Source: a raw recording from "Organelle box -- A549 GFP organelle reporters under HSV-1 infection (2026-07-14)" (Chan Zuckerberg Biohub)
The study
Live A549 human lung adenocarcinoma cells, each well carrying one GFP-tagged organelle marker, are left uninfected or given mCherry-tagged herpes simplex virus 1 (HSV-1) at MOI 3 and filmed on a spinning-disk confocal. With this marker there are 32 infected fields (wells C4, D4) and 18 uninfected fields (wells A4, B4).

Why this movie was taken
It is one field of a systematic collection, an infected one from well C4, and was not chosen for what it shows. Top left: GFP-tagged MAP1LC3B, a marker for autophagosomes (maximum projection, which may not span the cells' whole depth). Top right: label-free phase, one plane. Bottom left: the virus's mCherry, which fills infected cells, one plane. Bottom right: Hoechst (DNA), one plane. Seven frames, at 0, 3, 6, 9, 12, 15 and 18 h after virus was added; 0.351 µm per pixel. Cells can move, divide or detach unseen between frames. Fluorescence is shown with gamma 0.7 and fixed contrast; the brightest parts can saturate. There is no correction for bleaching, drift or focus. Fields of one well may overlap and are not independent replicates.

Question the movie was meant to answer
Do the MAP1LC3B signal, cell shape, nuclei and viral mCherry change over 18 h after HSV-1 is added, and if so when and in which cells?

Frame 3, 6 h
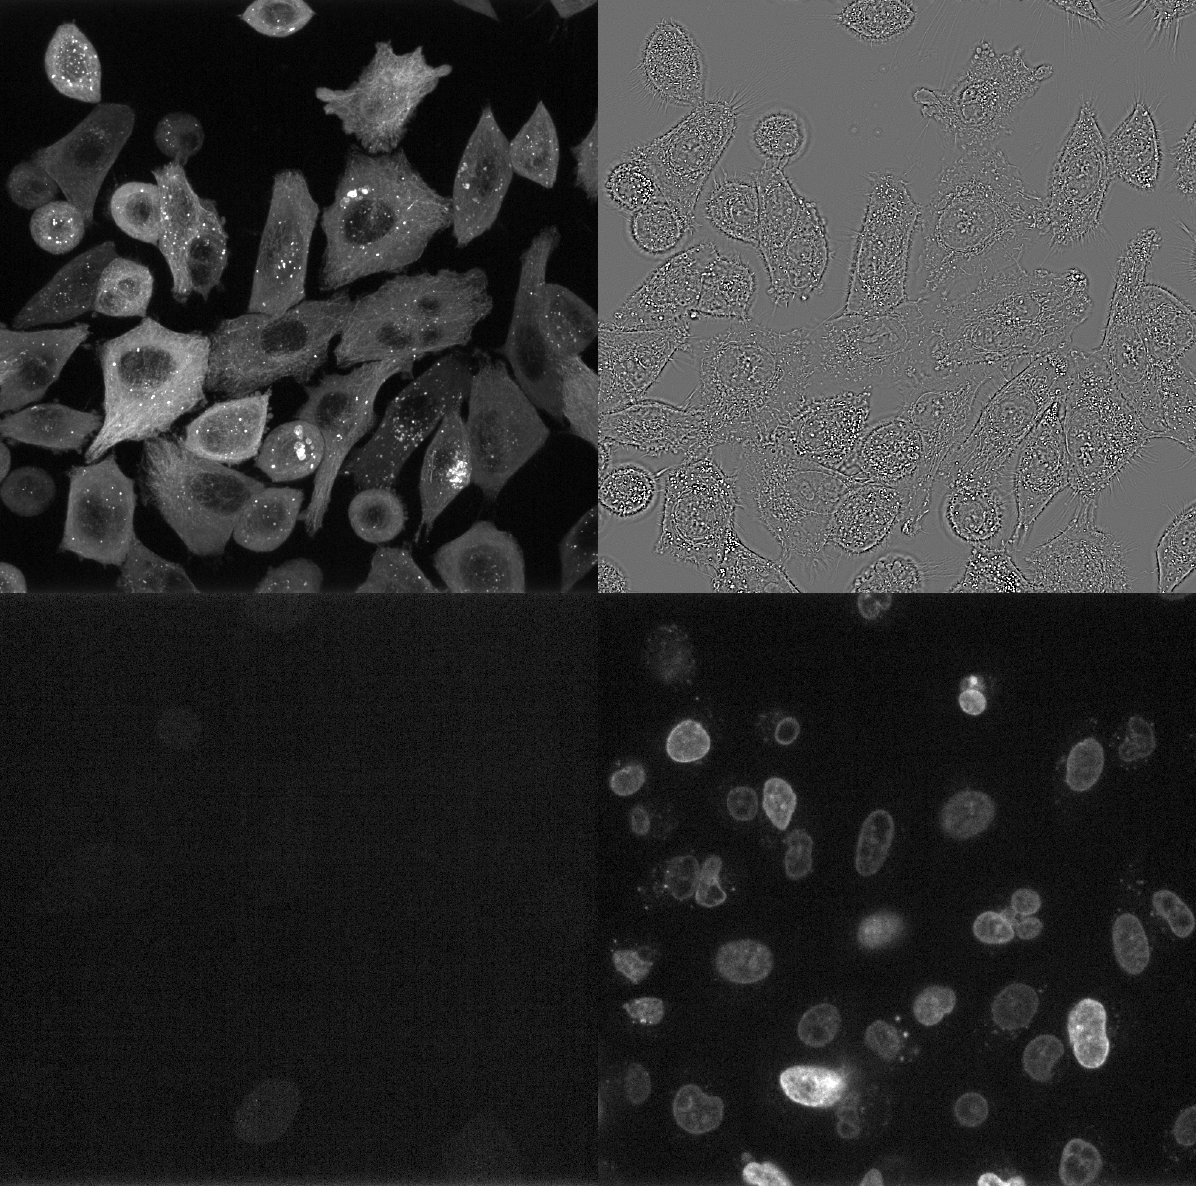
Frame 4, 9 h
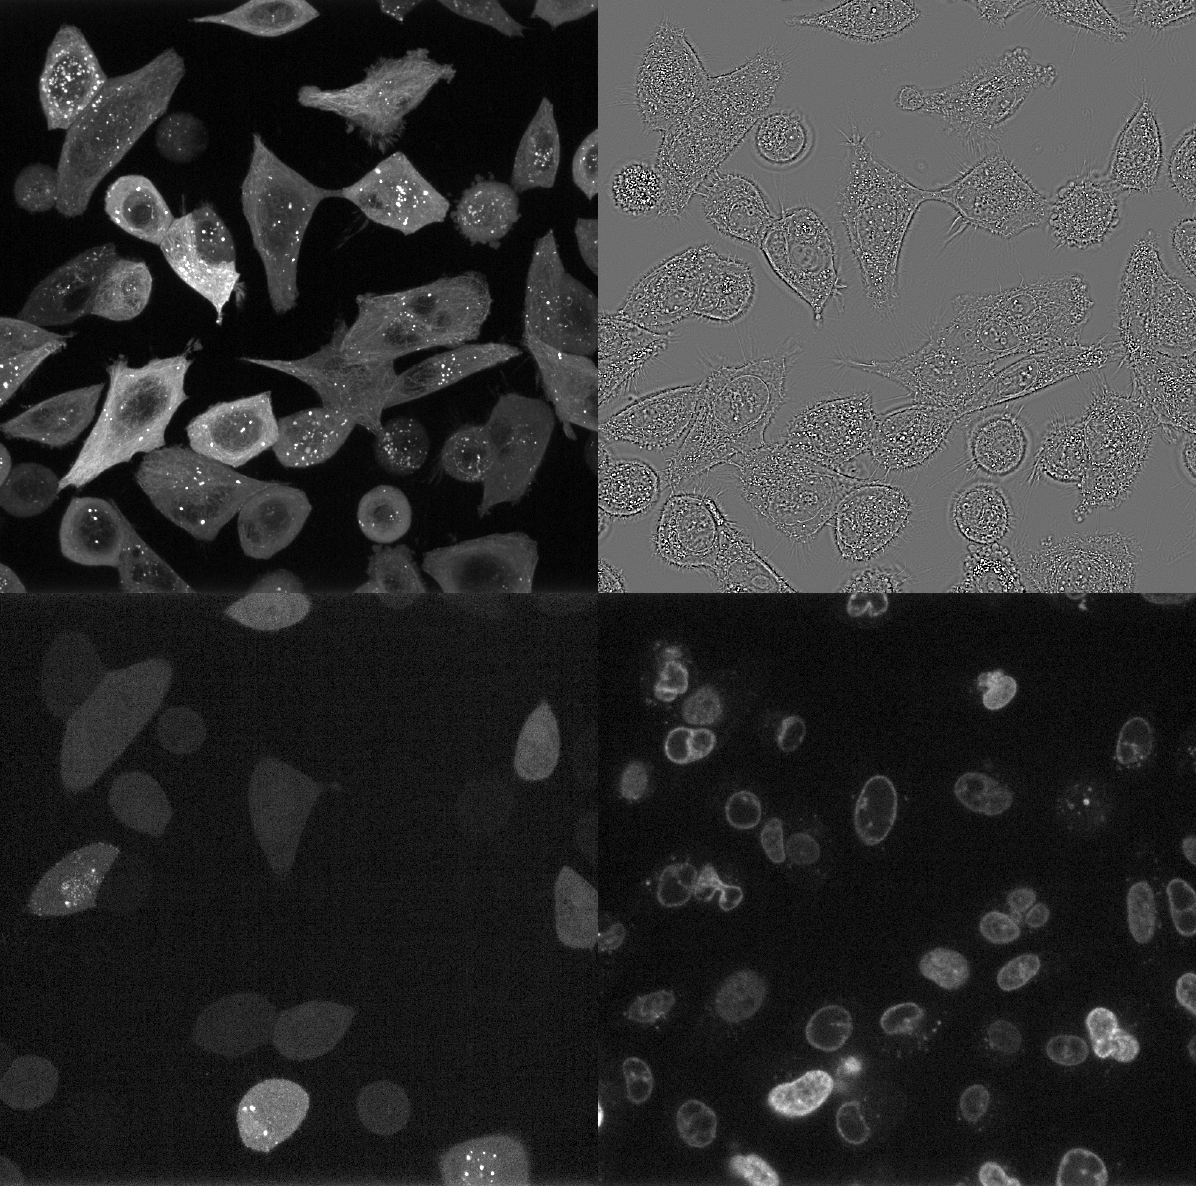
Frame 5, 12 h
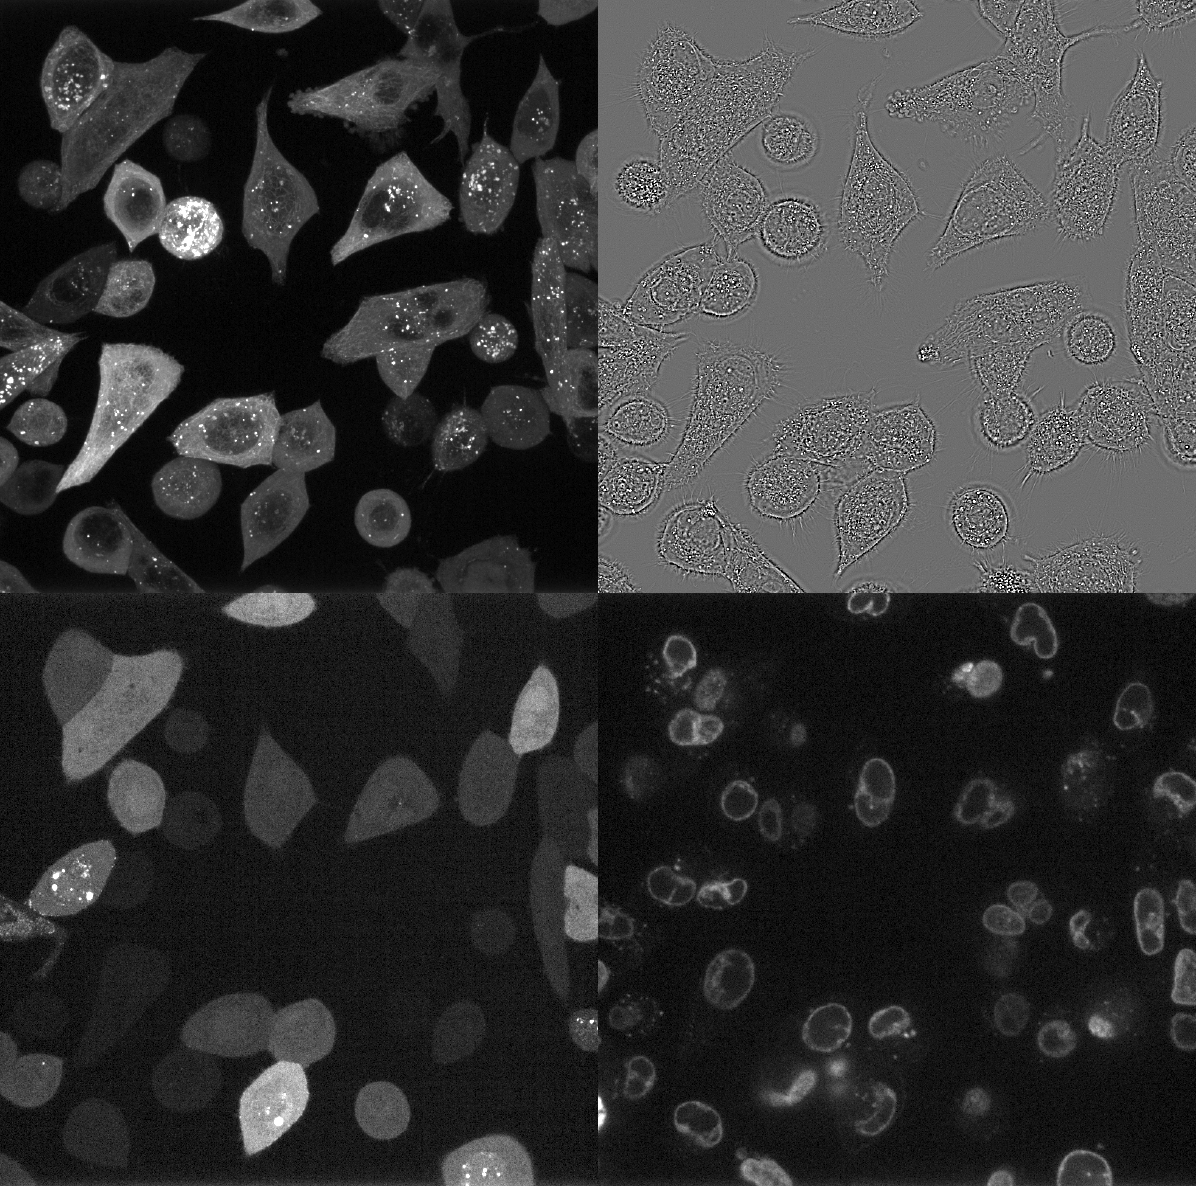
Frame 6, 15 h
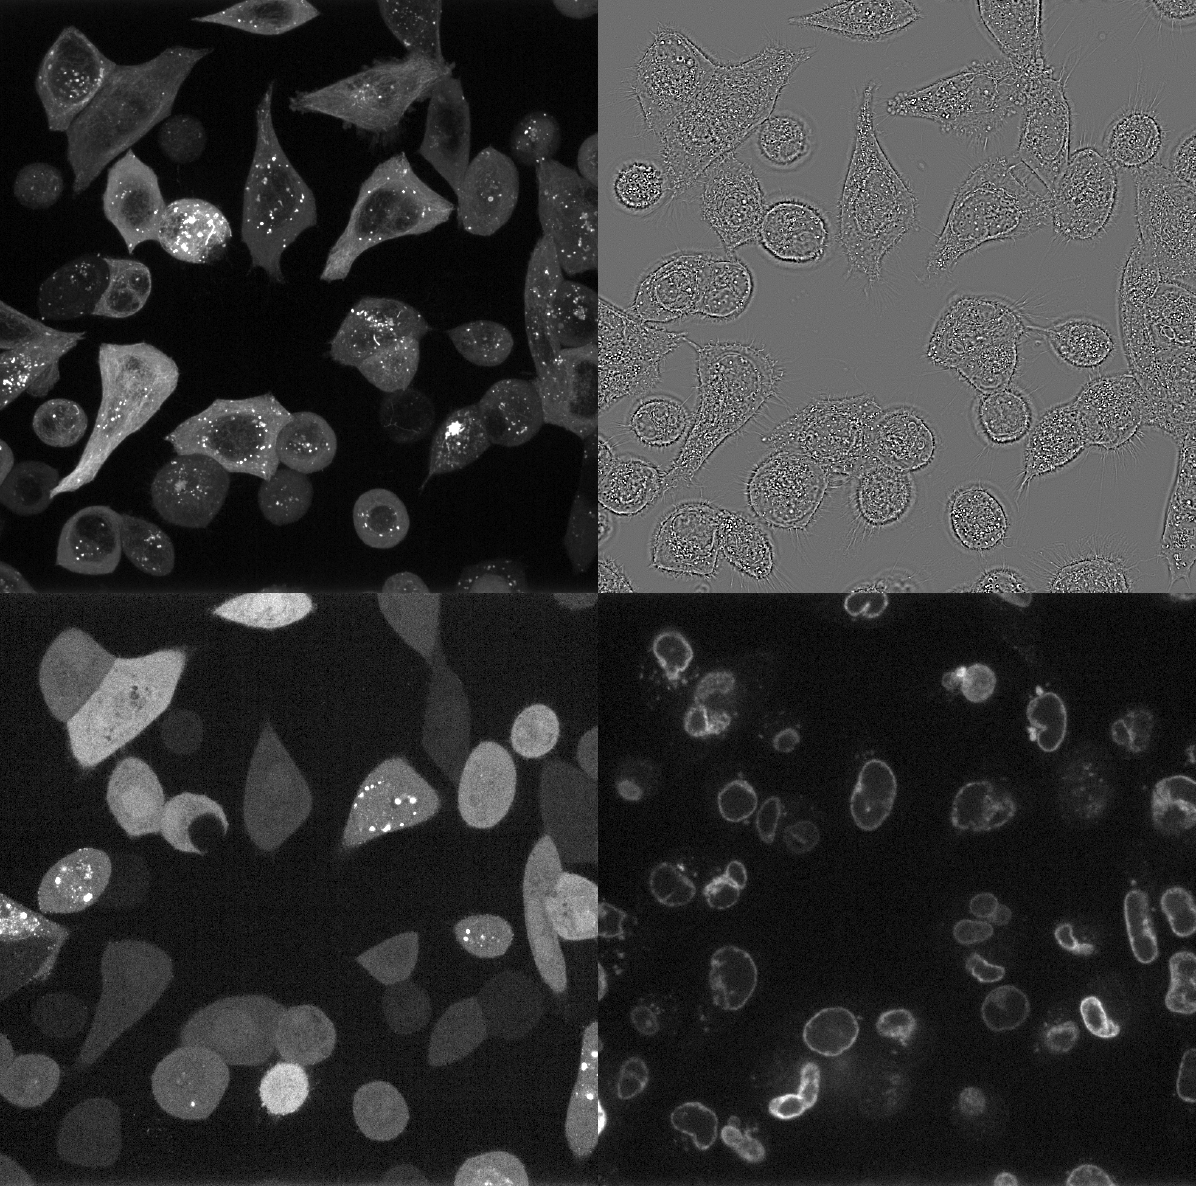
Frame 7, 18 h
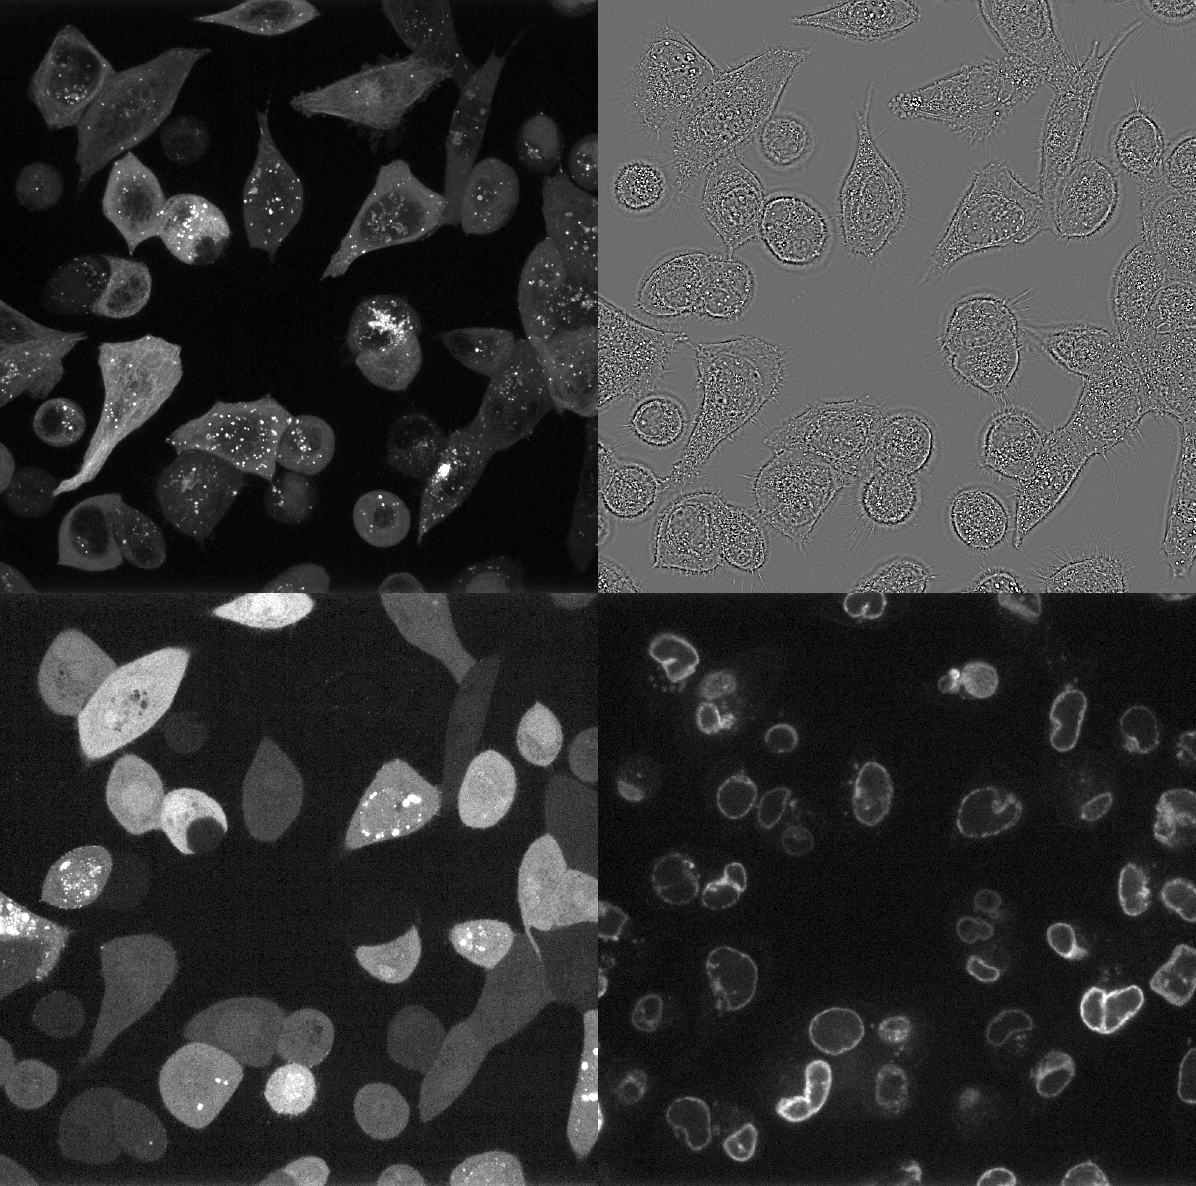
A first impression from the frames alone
An mCherry-negative multinucleate cell retracts, gathers a large LC3B mass and later develops more rimmed nuclei. Seen: the cell has no detectable mCherry through 18 h, yet its LC3B goes from scattered puncta at 12 h to clustering at 15 h and a large, bright perinuclear mass at 18 h as it rounds. Its nuclei look more rimmed at 18 h. Inference: infection may be abortive or blocked before reporter expression, or the cell may show a bystander or innate response. A cell with abnormal nuclei could also have unusual DNA sensing; in other work cGAS-STING activation can drive LC3 lipidation.

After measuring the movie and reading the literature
Late-reporting infected cell gathers autophagy marker before glowing
A cell with several nuclei that looked virus-negative gathered a large clump of the autophagy marker LC3 and rounded up, but the virus's red signal was just appearing in it at 18 h, so it looks like a slow infection and not a resistant or bystander cell.

This concerns one multinucleate cell. Viral genomes, STING and autophagic flux cannot be tested here, and no later frame shows whether its mCherry keeps rising.

The cell has three or four grouped nuclei or lobes at 0 h, so this precedes infection. It retracts at 15 h and by 18 h is round with one large LC3 mass. The largest connected object grows from 14 to 61 to 301 pixels at 12, 15 and 18 h; summed puncta signal rises 2.8-fold. Maximum projection of a rounding cell can merge puncta and helps make the mass look single, but puncta signal was already rising from 6 to 12 h while the cell was spread.

The premise that it stays mCherry-negative fails. At 18 h it reads 11.4 against 9.2-9.5 background, above the maximum of 278 empty patches (10.9). The signal is 3.2-4.4 above earlier frames at every distance from bright mCherry, against 0.3-1.3 outside cells, and cell interiors in uninfected fields add at most 0.7. It steps up at the cell's own outline. Against: it rests on one frame and is about 2% of the neighbour; one automatic pass with a cruder background gave zero. Nuclear rimming is outside the uninfected range only at 18 h (index 2.1; 0 of 112 uninfected); the 6 h value of 1.0-1.2 is not (19 of 75 uninfected at or above 1.0). Chromatin moved to the nuclear edge is known in HSV-1 infection. The first reader's refutation condition, a late normal infection, is largely met.

Of 9 LC3-cluster cells followed by eye, 5 clustered with mCherry at background and turned positive 3-6 h later, 1 stayed negative to its last frame, and 3 already had faint or clear mCherry when clustered. These cells were chosen for their LC3, so this is not a rate. One match is mononucleate, and one uninfected trinucleate cell made no mass, so multinucleation is not needed. Masses of at least 150 pixels occurred in 4 of 64 segmented infected cells and 0 of 42 uninfected, a weak difference; the pooled negative link with mCherry (-0.28) is absent in the main field (+0.10).

The nearest opened paper reports LC3 clusters in antigen-negative neurons of HSV-1-infected ganglia and allows for infection below detection. What is left as new is only the order in a few followed A549 cells. Cause and mechanism are untested, and GFP-LC3 aggregation remains possible.

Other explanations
(1) Abortive infection or block before reporter expression: mCherry does appear, against a complete block; a weak infection that never progresses is not excluded (about 10%). The D4_7 cell still negative at 15 h could be such a case.
(2) Bystander or interferon response with no virus in the cell: mCherry onset and rimming at 18 h are against it (about 4%). 
(3) Glare or a small fusion pore from the bright neighbour: glare is disfavoured because the signal is flat with distance and exceeds background outside cells at equal distance; a pore is not tested (about 6% together).
(4) DNA sensing from abnormal multiple nuclei: a mononucleate C4_0 cell behaves the same, and the one uninfected trinucleate cell followed gains only scattered puncta. Not supported, n = 1 each.
(5) Rounding under a maximum projection can pile puncta into one mass and merge depth. It contributes to 'largest object'; it cannot by itself explain the rise in summed puncta GFP from 6 to 12 h while the cell was spread, but its share of the 15-18 h rise is unknown.
(6) Autophagy-independent GFP-LC3 aggregates: not excluded.

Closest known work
Nearest: PMC6401484 (opened, passages). In HSV-1-infected mouse ganglia, LC3 clusters lie almost entirely in viral-antigen-negative neurons, linked to interferon and low Vps4; the authors say some such neurons may be infected below detection. Same: large LC3 accumulations in antigen- or reporter-negative cells. Differs: neurons, not followed in time. What is left as new: a few A549 cells followed from LC3 cluster to reporter onset.
PMC6570482 (opened, passages): variable timing of HSV-1 gene expression and antiviral programme in rare abortive cells; fibroblasts; LC3 not seen in the passages read.
PMC6832731 (opened, passages): chromatin moves to the nuclear edge as HSV-1 replication compartments grow; explains rimmed nuclei.
PMC12294389 (opened, passages): GFP-LC3B cytoplasmic puncta in HSV-1-infected cells; warns of autophagy-independent GFP-LC3 aggregates.
PMC11311385 (opened, passages): LC3-I and autophagy receptors fall from 4-8 h in bulk infected cells, attributed to early xenophagy; no single-cell order.
PMC9655901 (not opened; search abstract only): review of ICP34.5 and its debated inhibition of autophagy.

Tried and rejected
Neighbour glare and cell autofluorescence as the 18 h mCherry. Virus-made syncytium (nuclei grouped at 0 h). My first claim that nuclear rimming began by 6 h: withdrawn, as it was inside the uninfected range. Multinucleation as the cause. A whole-field search for LC3 objects also flagged uninfected A4_5 (15 objects of at least 100 px over six frames, 0 at 18 h; B4_8 0 in all seven); the one flagged cell enlarged was a diffusely bright binucleate cell with no mass, and the rest were not individually enlarged. Per-cell search: objects of at least 150 px in 4 of 64 infected cells at the last frame, 1 of 65 at 12 h, 0 of 42 uninfected at 18 h and 0 of 24 at 12 h; one of the 4, in the main movie near x 127, y 396, was not checked by eye. Segmentation omitted edge and many other cells; 4 of 64 against 0 of 42 is not a strong difference.

